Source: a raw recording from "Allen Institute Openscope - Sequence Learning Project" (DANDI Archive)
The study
Head-fixed mice on a running wheel passively watch three 2 s natural movie clips (A, B, C) while two-photon microscopy images several visual cortical areas, to ask whether neurons come to predict a learned sequence. Random-order sessions come before and after fixed-order training.

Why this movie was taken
It is one recording of many, not chosen for its content, and may be uneventful. It is from a training session (repeats 376-386 of 500 of A-B-C; one earlier training session on record), 38 min in. Awake female mouse, 161 days old, Cux2-CreERT2;Camk2a-tTA;Ai93; lateromedial visual cortex (LM), 175 µm deep. GCaMP6f in upper-layer excitatory neurons brightens when a cell fires. Left: fluorescence. Right: same field as dF/F against each pixel's median in this clip, 0% black to +54% white, so steady signal looks dark; flickering speckle is noise. 142 frames, 0 to 59.26 s, about 0.42 s apart, each averaging 4 raw frames, so fast events are blurred. Motion-corrected, cropped, shrunk, smoothed; 1.17 µm per pixel. Clips run back to back: A starts at -1.3, 4.7, 10.8 s and so on about every 6 s to 58.8 s; B follows 2 s after A, C 2 s after B. Recorded running speed is 0 cm/s throughout.

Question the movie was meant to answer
Which cells, if any, change in brightness during the repeated sequence, when, and is any change tied to a particular clip?

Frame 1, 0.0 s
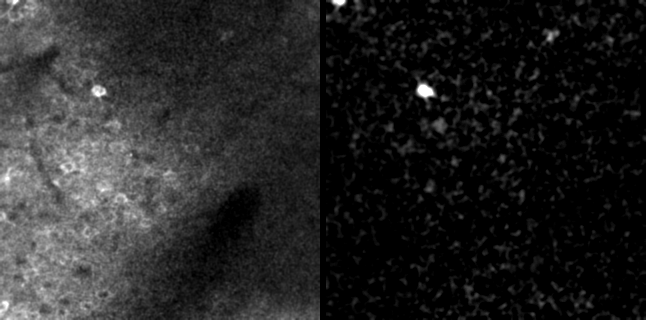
Layer 2/3 excitatory neurons of LM, a higher visual area fed largely by primary visual cortex, fill this field and report their firing through GCaMP6f. Spikes open voltage-gated calcium channels, and calcium binding makes the sensor brighter; known GCaMP6f kinetics give a fast rise and a decay over several hundred milliseconds, so each transient outlasts its spikes. The sensor is largely kept out of the nucleus, so many somata look like rings, while absorbing blood in vessels probably casts the dark branching bands and the broad shadow where few cells can be judged. The experiment asks whether hundreds of A-B-C repeats leave cells locked to one clip, or firing ahead of an expected one.

At this moment, about 1.3 s into clip A in a stationary mouse, activity is sparse, as is typical of upper-layer cortex. One soma just below the upper vessel stands far above its own median, and another at the field's corner is also active. A weaker patch within the dim region may be a third cell. Most other visible somata sit near baseline, so their rings reflect resting sensor level rather than firing. These active cells may be answering clip A or firing spontaneously; only recurrence at later A presentations can separate the two.

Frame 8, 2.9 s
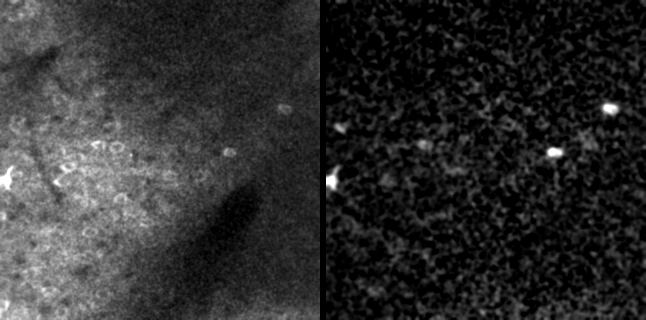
A small, scattered group of LM neurons fires together around the B-to-C transition, after a lull through much of clip B. The cells active at 0.0 s are back at baseline by 0.4 s, consistent with brief firing followed by calcium clearance, and almost nothing rises above noise until a cell beside the thin vessel brightens modestly at 2.1-2.5 s. A cell at the lower edge is also active at 2.5 s, late in B.

By 2.9 s, about 0.2 s into C, both have faded and different neurons dominate: two in the shaded region and one at the field's edge, whose lit extension is probably a dendrite, plus weaker ones. Visual latencies in mouse cortex are short enough for a C-onset response, but late-B drive, anticipation or shared spontaneous input fit too, because frame averaging blurs onset. Resting rings elsewhere keep their places and contrast, so a depth shift is an unlikely cause. Later C onsets will test this.

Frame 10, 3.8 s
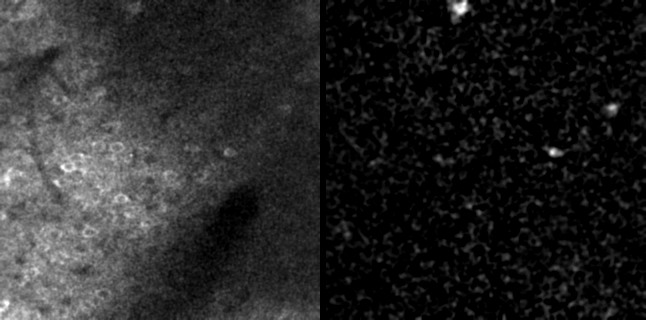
The small ensemble active at the start of clip C gives way to a different cell within about a second, so these neurons fire in staggered bouts rather than as one synchronous burst. The edge cell with the lit process is near baseline by 3.4 s, while the two neurons in the shaded region stay strongly active and a weaker cell on the opposite side of the field reaches its peak. By 3.8 s that cell has gone quiet and the shaded pair is fading. The pair probably kept spiking into C, then stopped, leaving calcium to be pumped out and unbind from the sensor.

At 3.8 s, about 1.1 s into C, a new soma at the upper border becomes active. Its delay could reflect tuning to a later part of the clip, since natural movies change from moment to moment, but spontaneous firing could also explain it. One pass through C cannot separate these.

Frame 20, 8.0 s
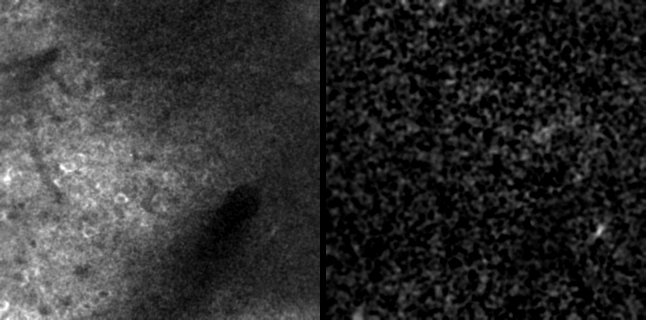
LM keeps handing activity from one small set of neurons to another, with no shared burst at either clip change. Late in C, at 4.2 s, the soma below the upper vessel that was active in A at 0.0 s fires strongly again, so it is not tied to one clip. A mid-field cell fires with it and is fading by 4.6 s, when a shaded-region cell is also faintly lit. At 5.0 s, 0.3 s into A, these give way to a soma near the thin vessel and signals at two field edges. The next A reaches the phase seen at 0.0 s by 5.9 s, yet the cells active then stay at baseline, which further weakens a reliable clip-A response.

The strongest new event straddles the A-to-B change: a lower-field soma, at baseline at 5.9 s, is already bright at 6.3 s, 0.4 s before B, and more intense at 6.7 s, probably from a spike burst; it is much dimmer 0.4 s later. Because it starts before B, late-A drive, anticipation or spontaneous firing fits better than a B response. By 8.0 s, mid-B, only a small elongated signal, perhaps a dendrite, and a weak lower-edge cell stand out. The whole field is then slightly brighter, even inside the vessel shadow, so much of that faint rise is probably stray screen light rather than calcium.

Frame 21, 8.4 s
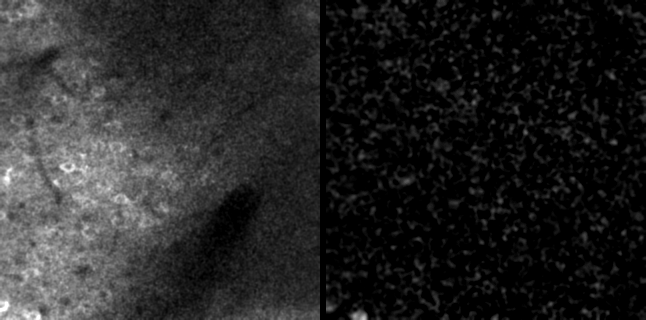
LM is nearly silent late in clip B, except for one lower-edge neuron that keeps getting brighter, from weak at 8.0 s to the clearest signal in the field at 8.4 s. Its rising calcium suggests spiking continued through this interval, about 1.7 s into B and 0.3 s before C. A lower-edge cell was also active at 2.5 s, at nearly the same phase of the previous B, but it lay on the opposite side of the field, so a different neuron fired each time and this is not a recurrence. Tuning to late-B imagery, anticipation of C and spontaneous firing all remain open after one pass.

The elongated signal in the shaded region disappears while the resting rings keep their contrast. Brief calcium in a dendrite therefore fits better than a process moving through the focal plane, although no resting structure is visible there to prove it.

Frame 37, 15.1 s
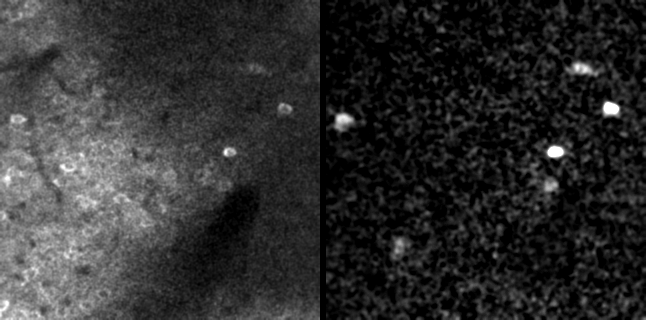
Just after C begins, several LM neurons fire together, giving the clearest sign so far of clip-linked activity. At 15.1 s, 0.3 s into C, two somata in the shaded region flare from baseline, joined by one beside the opposite edge, an elongated source that may be a soma or dendrite, and two weaker cells. All these sites were near baseline at 13.9 s, mid-B. The two shaded somata occupy the same sites as the pair that led at 2.9-3.4 s, so the same neurons have fired strongly on two C passes.

The intervening C is not a complete miss: at 9.2 s, 0.5 s in, the upper cell of the pair rises modestly and the lower one only faintly, before a mid-field soma near the thin vessel fires strongly at 9.7 s. The pair may thus be driven by the start of C with a gain that varies between passes; learned anticipation is less likely because neither cell rises before C, and shared spontaneous input remains possible. Clip A drew no clear response at 11.8 s, and B only faint signals at 13.0 s. The thin streak at 13.9 s is probably an active process.

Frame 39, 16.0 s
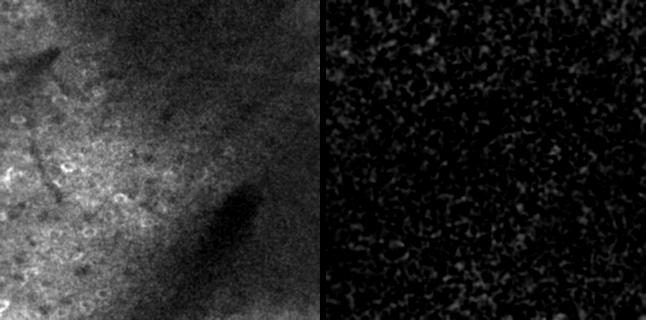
The ensemble that fired at the start of C shuts down within about a second, leaving LM silent 1.2 s into the clip. By 15.6 s the two strong neurons in the shaded region have dimmed together and the weak lower cell is at baseline, which suggests spiking stopped soon after C began and calcium was then cleared. One neuron beside the broad vessel shadow joins late, lit only at 15.6 s, so recruitment is again staggered.

By 16.0 s all these transients are gone. The cell at the opposite edge is still visible as a dim resting ring and other rings keep their contrast, which favours real decay over a change of depth.

The upper-border neuron active at 3.8 s and the mid-field one at 9.7 s, at similar phases of C, stay quiet now. Neither has yet repeated at that phase, so mid-C tuning is unproven for both, while C-onset drive to the shaded pair is the stronger possibility.

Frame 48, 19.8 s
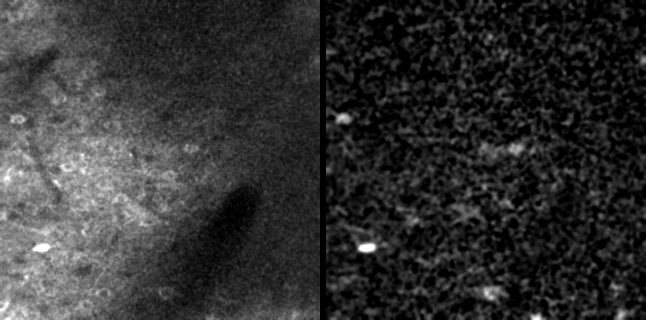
LM neurons again take turns through clip A, then a new set lights up midway through B after a near-silent gap. As C gives way to A at 16.8 s, one shaded-region soma is active. Just after A begins, a cell near the thin vessel brightens modestly at 17.2 s and is almost gone by 17.7 s. It is a different cell from the one lit near that vessel at 5.0 s, so no early-A recurrence is shown.

Later in A, at 18.1 s, another soma beside the thin vessel bursts strongly. At 18.5 s, two adjacent sources at the field edge brighten with thin processes, probably dendrites carrying calcium, as does one mid-field soma. All are near baseline by 19.3 s.

At 19.8 s, 1.0 s into B, a lower-field soma flares from baseline, joined by several weaker cells. It is not the soma that flared at 6.7 s, which lies elsewhere in the lower field. The tissue between cells also brightens, more in labelled neuropil than in the vessel shadow, so shared input to many fine processes probably adds to a smaller amount of stray screen light.

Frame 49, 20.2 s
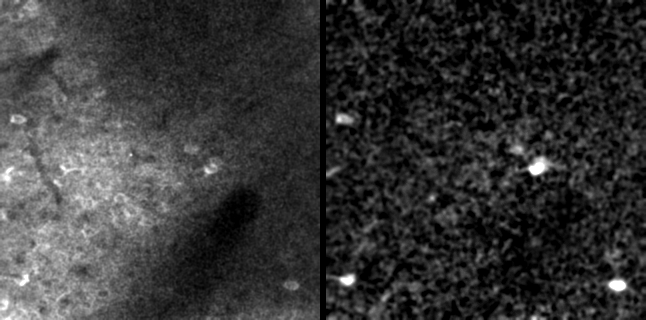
LM exchanges many of its active cells within 0.4 s as clip B nears its end, 1.4 s in and about 0.6 s before C. Three newcomers dominate: a soma beside the broad vessel shadow, with faint side processes that are probably dendrites, one deep in the shaded region, and one at the opposite edge with a lit process. All were near baseline at 19.8 s, so any spiking was recent. A cell near the thin vessel, one at the lower edge and a weak mid-field cell carry over from 19.8 s, so the turnover is partial. The newcomers precede C, so late-B drive or anticipation is possible, but near-silence at this phase at 8.4 s argues against reliable tuning.

The brilliant lower-field soma has almost faded into the neuropil. A loss this fast fits a short burst followed by calcium clearance, because GCaMP6f decays over a few hundred milliseconds, and the resting rings show no gain in contrast that would point to a new focal depth. The background glow between cells persists, as if many fine processes were still receiving input.

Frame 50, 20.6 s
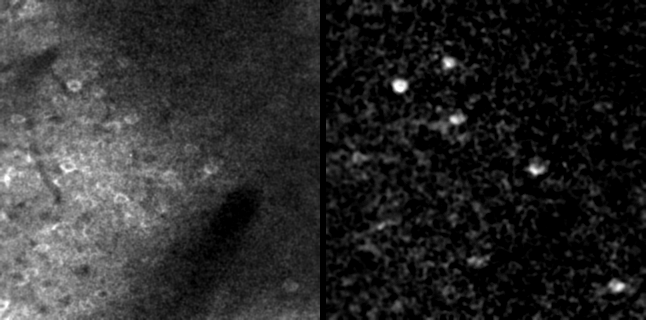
LM turns over much of its active set again as clip B ends: three somata rise from baseline at 20.6 s, about 0.2 s before C, while the earlier group fades. The strongest newcomer, below the upper vessel, appears as a clear ring of cytoplasmic GCaMP6f; the others lie mid-field and at the border of the shaded region. The neurons beside the broad vessel shadow and deep in the shade dim without vanishing, consistent with spiking slowing or stopping and calcium clearing. The edge soma with the lit process drops to baseline.

Late-B drive or anticipation of C could recruit the newcomers, but similar late-B moments at 2.5 and 8.4 s did not show this group. The soma below the vessel is a neighbour of the one active at 0.0 and 4.2 s, not the same cell, so this is its first clear firing.

The cell beside the shadow keeps the same partial ring as it dims, so its change from solid to crescent in dF/F is what a fading, no longer saturated signal would show, without any movement in depth.

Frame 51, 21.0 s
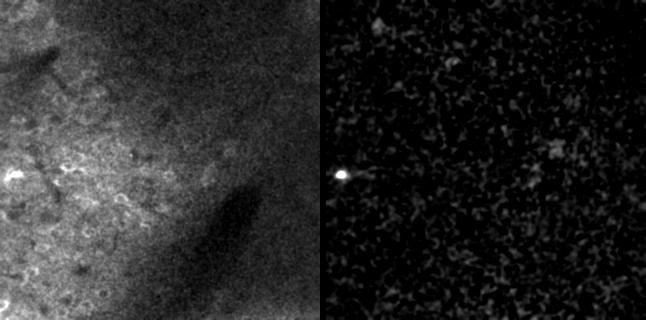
As clip C begins, LM's activity collapses almost to a single neuron: a soma at the field edge beside the thin vessel flares from baseline, while every cell prominent at 20.6 s falls to or near baseline. A faint process beside it also lights, probably a neurite sharing its calcium. The structure was already visible before the flare, so a spike burst is the likely cause.

The frame covers about 0.2 s into C, nearly the phase when an edge cell fired at 2.9 s, but that was the adjacent neuron. The present cell was also lit late in A at 18.5 s, so its firing is not tied to C onset. The shaded pair gives no comparable flare, only a faint rise at the lower cell's site, which shows that its C-onset response is unreliable from pass to pass.

The resting rings are no weaker than at 20.6 s, so the sudden quiet reflects cells that stopped spiking and cleared their calcium rather than a change of focal depth.

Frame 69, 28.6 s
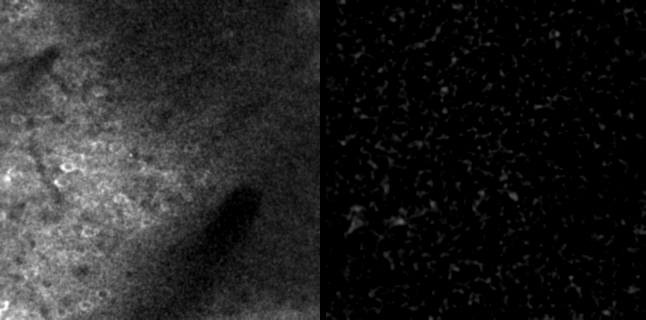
LM keeps firing in small, changing groups, and the shaded-region pair is active early in C again. The edge neuron that flared at 21.0 s stays bright until 21.9 s, nearly a second of sustained activity. At 22.3 s, late in C, two somata below the upper vessel lead, with a weaker lower-field cell and one at the far corner. The brighter is the cell that fired at 0.0 s in A and 4.2 s in C. All are at baseline by 23.5 s, 0.7 s into A. A different, elongated source in the shade flares right at the A-to-B change (24.8 s), too early for a developed B response. Mid-B at 26.1 s, only one weak cell remains.

At 26.9 s, 0.1 s into C, the pair begins to rise at the same sites as before, and by 27.3 s both neurons are clearly active. The same two cells led at 2.9 and 15.1 s and were partly active at 9.2 s, so recurrence at C onset is now hard to attribute to chance. At 27.7 s, about 0.9 s into C, the upper-border neuron seen at 3.8 s fires strongly at nearly the same phase, its second such event and a sign of tuning to later C imagery.

By 28.6 s, just before A, all are silent, consistent with calcium clearance; only faint lower-field patches remain, giving no clear sign of anticipatory firing.

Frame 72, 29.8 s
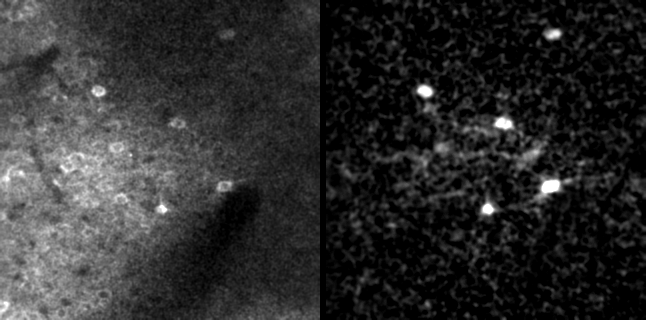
LM breaks a near-silent start to clip A with the broadest co-activation noted so far. Through 29.0 s, 0.3 s into A, almost nothing rises above noise, and at 29.4 s only a far-side neuron in the shaded region and a lower-edge cell light; both are at baseline by 29.8 s.

At 29.8 s, 1.0 s into A, five well-separated somata flare from baseline: below the upper vessel, mid-field, at the tip of the broad vessel shadow, in the lower mid-field and in the upper shade. The neuropil between them brightens well beyond the vessel shadow, in diffuse streaks that probably include calcium in dendrites and axons, so shared input, from the movie or from spontaneous network activity, could have recruited the group.

Two of the five, below the upper vessel and in the upper shade, were also lit together at 0.0 s, 1.3 s into A. Tight clip-A locking still looks unlikely: similar phases at 5.9, 11.8 and 24.0 s drew no response from them, and the first cell also fired in C at 4.2 and 22.3 s. The vessel-shadow cell was weakly active in C at 15.1 s. Resting rings are no sharper than before, so depth movement does not explain the flare.

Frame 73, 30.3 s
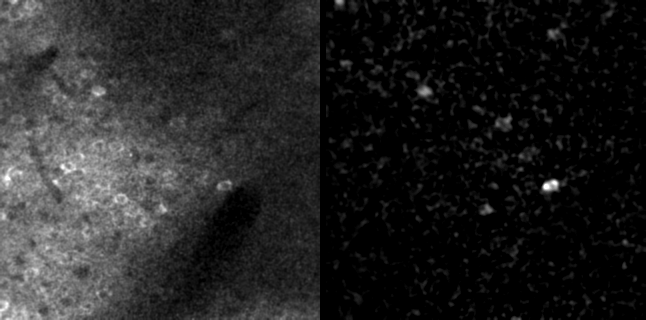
LM's co-active group shuts down together 1.5 s into clip A, with no comparable set of neurons replacing it before B. All five somata keep weak signals at their own sites at 30.3 s, which favours spiking that stopped and calcium that is now being cleared. The neuron at the tip of the vessel shadow remains brightest. It probably fired later or more strongly, and its solid flare has become a ring of cytoplasmic GCaMP6f around the nucleus, as expected when a saturated signal fades.

The diffuse streaks between the cells are gone too, consistent with shared input to dendrites and axons ending. Resting rings keep their contrast within noise, so this is a real loss of activity. Only a small signal at the upper corner is new. It comes from the same site that was active at 0.0 s, at nearly this phase of A, but that site was silent in the A passes between, so two events do not establish tuning.

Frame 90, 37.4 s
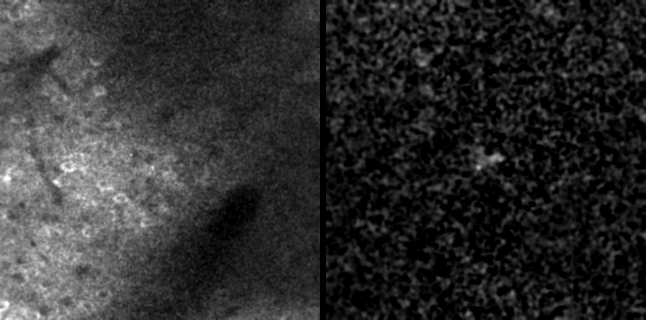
LM gives its strongest C-onset response so far, within otherwise sparse firing. After silence from 31.5 to 32.4 s in B, a lower-field soma and its attached processes, probably dendrites, flare at 32.8 s, right at the B-to-C change, too early for a developed C response. At 33.2 s, 0.4 s into C, both neurons of the shaded pair flare from baseline; by 33.6 s the upper one is nearly gone while the lower one is still bright. They also responded on the preceding C, so the pair can answer consecutive passes. At 33.6-34.0 s, 0.8-1.3 s into C, the upper-border neuron fires, as it did at this phase at 3.8 and 27.7 s. The same clip thus recruits the pair first and the border cell half a second later.

At 34.9 s, 0.1 s into A, the bright-ring neuron beside the thin vessel bursts with a long neurite. Its resting ring is visible before and after, so spiking explains this. The cells lit near that vessel at 5.0 and 17.2 s were different ones, so this is not an early-A recurrence.

Single strong events follow mid-field at 35.7 s and beside the thin vessel at 36.6 s, late in A. A far-shade ring at 36.1 s is gone by 37.4 s, 0.6 s into B, leaving one diffuse patch, probably neurites.

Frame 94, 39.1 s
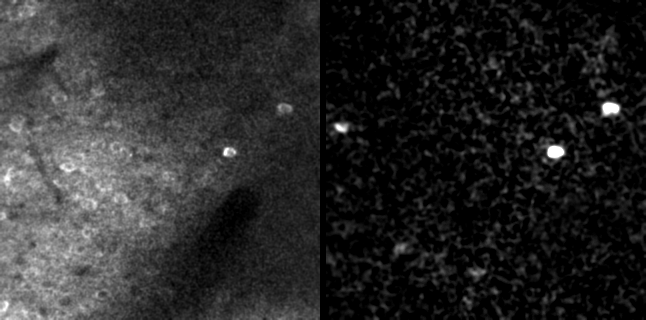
LM again answers the start of clip C with the same two strongly firing neurons in the shaded region, now well supported as C-linked. Both are at baseline at 38.7 s, about 0.1 s before C, and flare by 39.1 s, 0.3 s into it, with no ramp through late B. This favours a fast C-onset response over slow anticipation, although frame averaging could hide firing just before the change. The same cells fired strongly at 2.9, 15.1, 27.3 and 33.2 s, and partly at 9.2 s; of the earlier C passes only 21.0 s drew almost nothing. Their response is recurrent but variable in size, and brain state or ongoing network activity may set its gain. Work in mouse V1 found natural-movie responses to be brief episodes, precise in time but unstable in gain across weeks (PMC8397750).

A third soma, near the thin vessel at the field edge, fires with them, at the site that accompanied the pair at 2.9-3.4 s. Earlier, a mid-field neuron burst at 37.8 s, 1.0 s into B, and was quiet by 38.2 s, leaving LM nearly silent.

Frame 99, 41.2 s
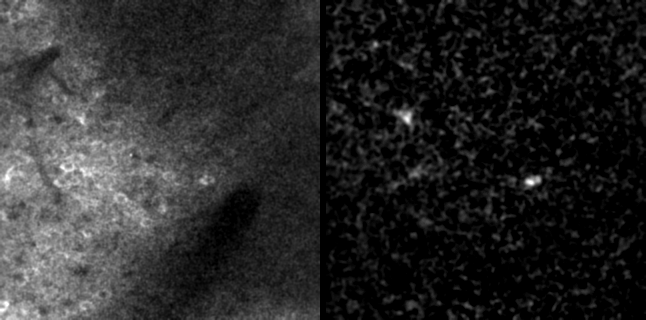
The shaded-region pair keeps LM's C-onset response going for about another half second, then stops well before A. Both neurons and the one near the thin vessel are still strongly active at 39.5 s, 0.7 s into C; by 39.9 s the pair has dimmed in place, and it is gone by 40.3 s. The fade at fixed positions fits spiking that ended, followed by calcium clearance.

As the pair fades, the upper-border neuron rises, faint at 39.5 s and clearer at 39.9 s, 1.1 s into C. The same cell fired at this phase at 3.8, 27.7 and 33.6 s and has not done so in A or B, which makes mid-C tuning likely even though some C passes, such as 16.0 s, left it silent. Pair and border cell together suggest that different moments of clip C drive different neurons.

LM is quiet as A begins at 40.8 s, with no anticipatory burst. By 41.2 s, 0.4 s into A, a cell near the vessel-shadow tip and one below the upper vessel brighten modestly. The first lit at the same site and phase at 23.1 s, a weak hint of an early-A response; both are distinct from the cells that flared at 29.8 s.

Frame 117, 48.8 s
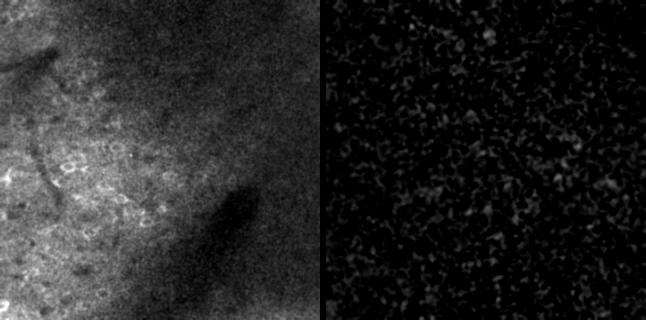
LM fires a strong small burst late in clip A, then a few C-linked and edge cells, before becoming quiet. At 42.0 s, 1.2 s into A, one soma beside the thin vessel, one mid-field and one at the upper edge flare; the first repeats a burst at the same site and phase at 18.1 s. At 42.4 s, about 0.4 s before B, the bright-ring neuron near the thin vessel joins. It keeps a resting ring before and after, so spiking explains its flare. All are at baseline by 43.7 s, leaving one shaded-region cell active in B.

At 45.0 s, 0.2 s into C, the edge neuron seen at 21.0 s flares again with a long, faint neurite, joined by a weaker lower-field soma. This cell also fired late in A at 18.5 s, and weakly at 47.9 s in A, so C onset is not its only trigger. The shaded pair stays at baseline at 45.0 and 45.4 s, a clear miss. The upper-border neuron nevertheless fires at 45.8 s, 1.0 s into C, so the two C-linked responses can fail independently, which argues against one common gate.

From 46.2 to 48.8 s there are only weak, isolated transients, suggesting real quiet without clear anticipation of B.

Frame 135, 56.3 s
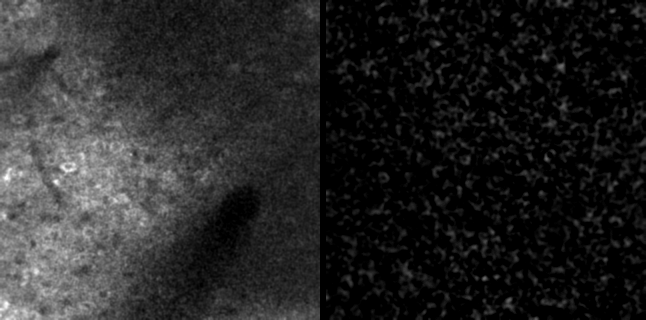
LM continues to hand activity between small sets of neurons, and its shaded pair almost misses the C at 51.3 s, 0.5 s in: the upper cell is at baseline and the lower one barely above noise. That phase lies within the strong response seen after 39.1 s, so the pair's response clearly varies between passes. Before it, late B is busy, with a lower-field and a corner soma lit at 50.4 s and a soma near the thin vessel at 50.9 s, 0.1 s into C. That last cell lit at the same site and phase at 26.9 s, making it another possible C-onset neuron. At 51.3 s only the upper-corner cell stands out, the site active in A at 0.0 and 30.3 s and therefore not clip-locked.

Towards the vessel-shadow tip, three mid-field somata then take separate turns: weakly late in C, moderately 1.0 s into A, and intensely from 55.1 to 55.5 s, early in B. The second also fired 1.0 s into A at 35.7 s, but in B at 19.8 s. The third shows a clear cytoplasmic ring, so a spike burst is likely, and it is joined by the lower-field neuron of 6.7 s. B-onset drive is possible, but earlier B onsets did not recruit the third cell.

By 56.3 s, 0.5 s before C, both are at baseline, with no clear anticipation; resting rings keep their contrast, so this quiet is real.

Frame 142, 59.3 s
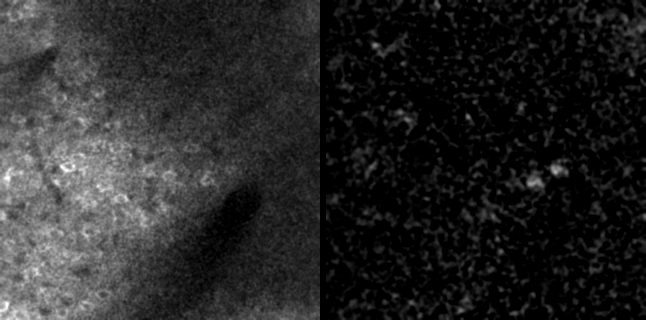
LM ends as it began, with small groups firing in turn, but the last C pass again recruits the C-linked cells, weakly. At 56.7 s, about 0.1 s before C, three lower- and mid-field somata rise together from baseline. Two fade by 57.2 s, 0.4 s into C, while the lowest intensifies, probably through continued spiking across the change; it is near baseline by 57.6 s, when a neighbour lights at a site that also fired 0.9 s into C at 27.7 s. Starting before C fits late-B drive or anticipation, but earlier B endings were often silent, and the lowest cell fired around A-to-B changes at 6.7 and 55.1 s.

At 57.2 s both members of the shaded pair rise weakly at their usual sites, the lower more clearly, so this is a small C-onset response. The upper-border neuron follows weakly at 57.6-58.0 s, 0.8-1.2 s into C, its sixth event at this phase. LM is then quiet until 59.3 s, 0.5 s into A, when two neighbouring somata near the vessel-shadow tip brighten, with a fainter signal below the upper vessel. One of the two lit at this phase at 23.1 and 41.2 s, so it may respond early in A. The shaded pair and the upper-border neuron are the cells best linked to a clip, both to C, with responses that vary in size and sometimes fail.

